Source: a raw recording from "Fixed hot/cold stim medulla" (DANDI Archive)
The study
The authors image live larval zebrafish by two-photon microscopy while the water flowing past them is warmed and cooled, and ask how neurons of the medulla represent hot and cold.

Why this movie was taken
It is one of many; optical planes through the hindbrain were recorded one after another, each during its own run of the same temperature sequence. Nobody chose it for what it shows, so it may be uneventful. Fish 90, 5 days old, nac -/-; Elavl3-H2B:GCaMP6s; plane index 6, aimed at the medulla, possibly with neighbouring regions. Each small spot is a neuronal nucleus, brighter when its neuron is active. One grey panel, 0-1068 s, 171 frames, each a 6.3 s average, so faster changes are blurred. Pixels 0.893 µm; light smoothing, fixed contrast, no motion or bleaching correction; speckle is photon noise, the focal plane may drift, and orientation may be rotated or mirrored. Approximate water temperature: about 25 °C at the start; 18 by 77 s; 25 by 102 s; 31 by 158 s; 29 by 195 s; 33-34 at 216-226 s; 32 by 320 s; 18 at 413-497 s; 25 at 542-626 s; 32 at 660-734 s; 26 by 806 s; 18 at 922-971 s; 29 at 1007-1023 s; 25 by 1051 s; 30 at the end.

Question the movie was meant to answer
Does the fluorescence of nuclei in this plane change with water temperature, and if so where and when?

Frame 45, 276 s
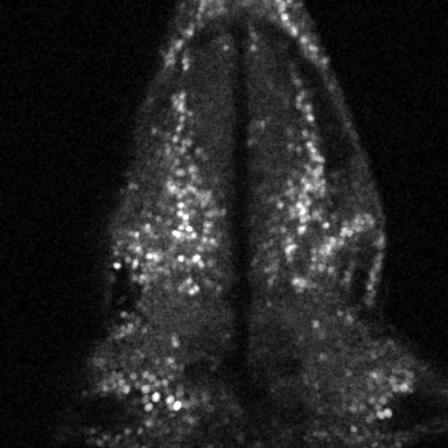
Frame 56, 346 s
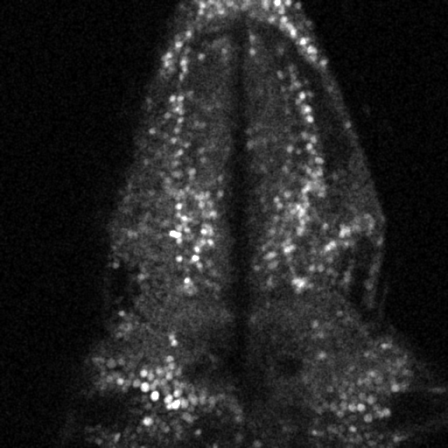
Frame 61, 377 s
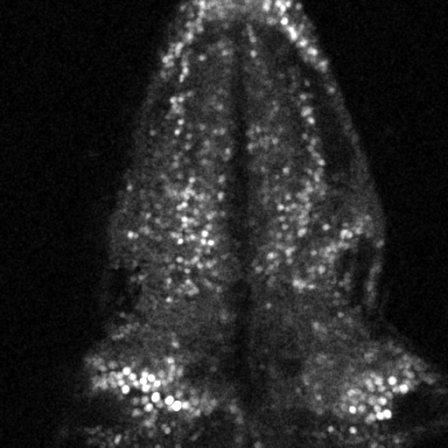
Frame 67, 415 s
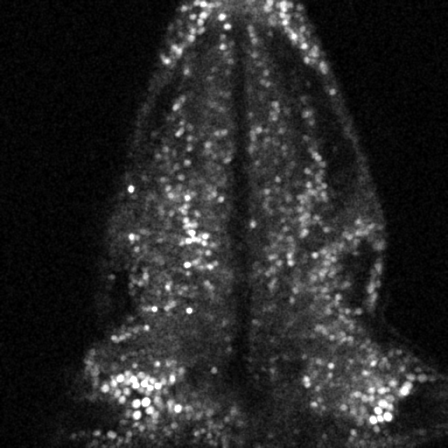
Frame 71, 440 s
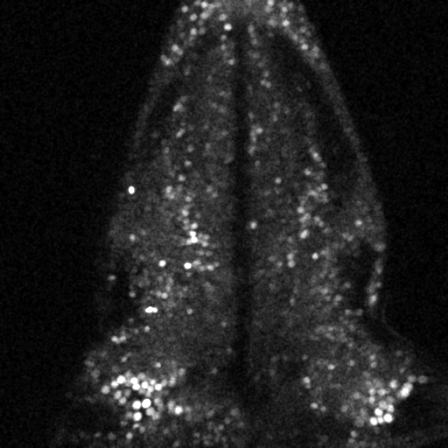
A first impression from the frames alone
Large-nucleus neurons respond to cooling only after a history of heat. Seen: both groups rise late in sustained heat (about 239-276 s and 704-735 s), then much more strongly as the water falls from 32 °C (320-390 s and 741-829 s). They decay in steady cold. They are weak in the first cooling from 25 °C and absent in the 1023-1051 s dip, so neither cold level nor falling temperature alone predicts them. Inference: they may compare present temperature with a slow memory of recent heat, signal relief from heat, or report an arousal state that heat builds up. Their large nuclei and compact bilateral grouping suggest a distinct cell class, but the movie does not identify it.

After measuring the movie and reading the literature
Brain cells that answer cooling after heat
In one young zebrafish, two matching clusters of brain cells lit up strongly both times the water cooled after minutes of heat, but only weakly both times it cooled just as far or further without recent heat; two other fish did not show this.

What could not be tested comes first. No ramp was repeated after different heat durations, and there was no tail record, inert marker or atlas. The available test in two other fish was negative: 3.2% and 0.5% of rostral ROIs passed, no more than chance, while 50% and 72% responded to every cooling. Depths are unmatched, so this may be anatomy, individual state or a true difference. The claim below concerns one fish.

In that fish, two groups at the wide, probably rostral, end of the plane respond little to the first cooling or early heat, rise late in heat, brighten strongly as water falls from 32 °C, and fade in steady cold. Unselected boxes show this on both sides. In the main plane 78 of 200 ROIs meet a two-episode criterion against a 1.1% null. In 119 nuclei chosen on episode 1, held-out responses were 3.21 to the second cooling from heat and 1.08 to a third cooling that began at 24.5 °C. The fall to 26 °C thus outweighed the fall to 18 °C, and at ~25 °C the cells are bright after heat but silent after cold. Both coolings from 32 °C were strong and both deep ones from 25 °C weak.

Absolute temperature cannot do this. A product of cooling below ~30 °C and a leaky heat memory predicted the second half (R2 0.67-0.81), while additive and integrator models failed. On another grid it held only in the main plane, 0.81 against 0.29 and 0.27. The history effect is seen; the gate is inferred.

Focus is the serious artefact. Tissue shifts ~9 px with temperature and the plane slides toward z7 when hot. At matched shift, cooling still exceeds heat two- to three-fold in z6, z7 and z9, but the second-episode match is weaker (4.52 vs 2.58, six pairs; almost none in z7 and z9). Averaging to 6.3 s cannot create minute-scale history.

Separate runs agree in part: 42% of ROIs in z7 and 27% in z9 pass, 2.4% in z13; the right-hand z9 box does not rise from heat to cooling. Weaker gated cells occur caudally, leaving room for a heat-built arousal state. Nuclei are ~20% larger by one measure and inconsistent by another.

Verdict: observation softened to 'much more strongly after heat', in one fish of three. Mechanism and cell class are untested. The nearest paper opened, PMC10310322, describes slow heating and cooling cells; what may be new is the minutes-scale heat dependence of a cooling response. My reading was partial.

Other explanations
1. Temperature-driven focal drift, ~8-10% as main cause; it surely changes amplitudes. For: ~9 px shift, z6 texture nearer z7 when hot. Against, at matched y-shift: heat vs cooling 2.06/6.55 (z6, 11 pairs), 2.62/5.26 (z7, 10), 1.98/5.14 (z9, 11); first 135 s vs steady cold 0.39/7.76 (6), 0.63/3.63 (10), 0.28/2.36 (10). Weak spot: second cooling vs after 850 s is only 4.52/2.58 in z6 (6 pairs), one pair in z7 (4.52/1.6), none in z9. y-shift is a proxy for z. Neighbouring z7 is also dim in its first cooling, 0.11/0.14 raw, vs 0.61/0.51 for z6 in cooling after heat, though z7's own cooling is 0.39/0.29.
2. Arousal, swimming or a heat-built brain state, ~35%. For: 15-19% of caudal ROIs in z6, z7, z9 pass the loose test, 3-7% the strict one; absent in two other fish. No tail record, so untested.
3. Slow heat integration with long decay alone, ~5%. For: late-heat rise; held-out correlation 0.78-0.87. Against: timing and amplitude wrong, held-out R2 negative.
4. Ordinary cold or cooling cells with a bigger response to a bigger drop, ~5% here. Against: 32 to 26 °C gives 3.21, 24.5 to 18 °C 1.08. Fits F95 and F91 better: there selected cells give 1.16 and 1.10 in the second cooling, below the third (1.88 and 2.77).
5. Indicator brightness or kinetics in cold, ~2%. Against: nearly dark at 18 °C in the first cooling. Slow indicator decay may lengthen the tail in steady cold.

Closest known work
Nearest opened: PMC10310322 (passages). Same: larval zebrafish, two-photon, nuclear GCaMP6s; temperature clusters include slow heating and slow cooling cells and mixed sensory-motor cells, and it cites integrator neurons (Haesemeyer 2019). Left as new: a minutes-long heat history deciding whether cooling drives a bilateral rostral group, in one fish.
PMC12151342 (passages): zebrafish thermal plaid, mixed selectivity with behaviour, second-scale temperature and swim history; no heat-then-cool gate in passages read.
PMC9946826 (passage): mouse cortical cool and warm cells, 2 s stimuli from a 32 °C adapted skin temperature; no prior-heat comparison in the passage read.
PMC6589718 (passages): human offset analgesia, where the sequence of noxious heat matters; analogy only.
PMC13742151 (abstract only): cold-responsive parabrachial cells and pain relief in mice.
PMC5985529 and PMC7299501 could not be opened: the zebrafish heat circuit and cerebellar decision papers remain unchecked and could contain overlap.

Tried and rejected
Focal drift as sole cause: matched-shift pairs and neighbouring planes speak against it, with few pairs for the second episode. Saturation: at most 0.3% of pixels in sampled frames. Bleaching: response recurs and floor returns. Linear, rate, running-mean and integrator models fail held out; thresholded sums predict weakly, and the product model is not robust to the grid in z7 and z9. Selection bias: unselected boxes in z6 show the same, but box means in z9 right do not. Generality: negative in two other fish, planes unmatched. 'Compact groups only': weaker gated cells occur caudally. Averaging: 6.3 s means and light smoothing cannot make minute-scale history effects, but single-plane recording without motion correction can add drift, and blur hides fast bursts.

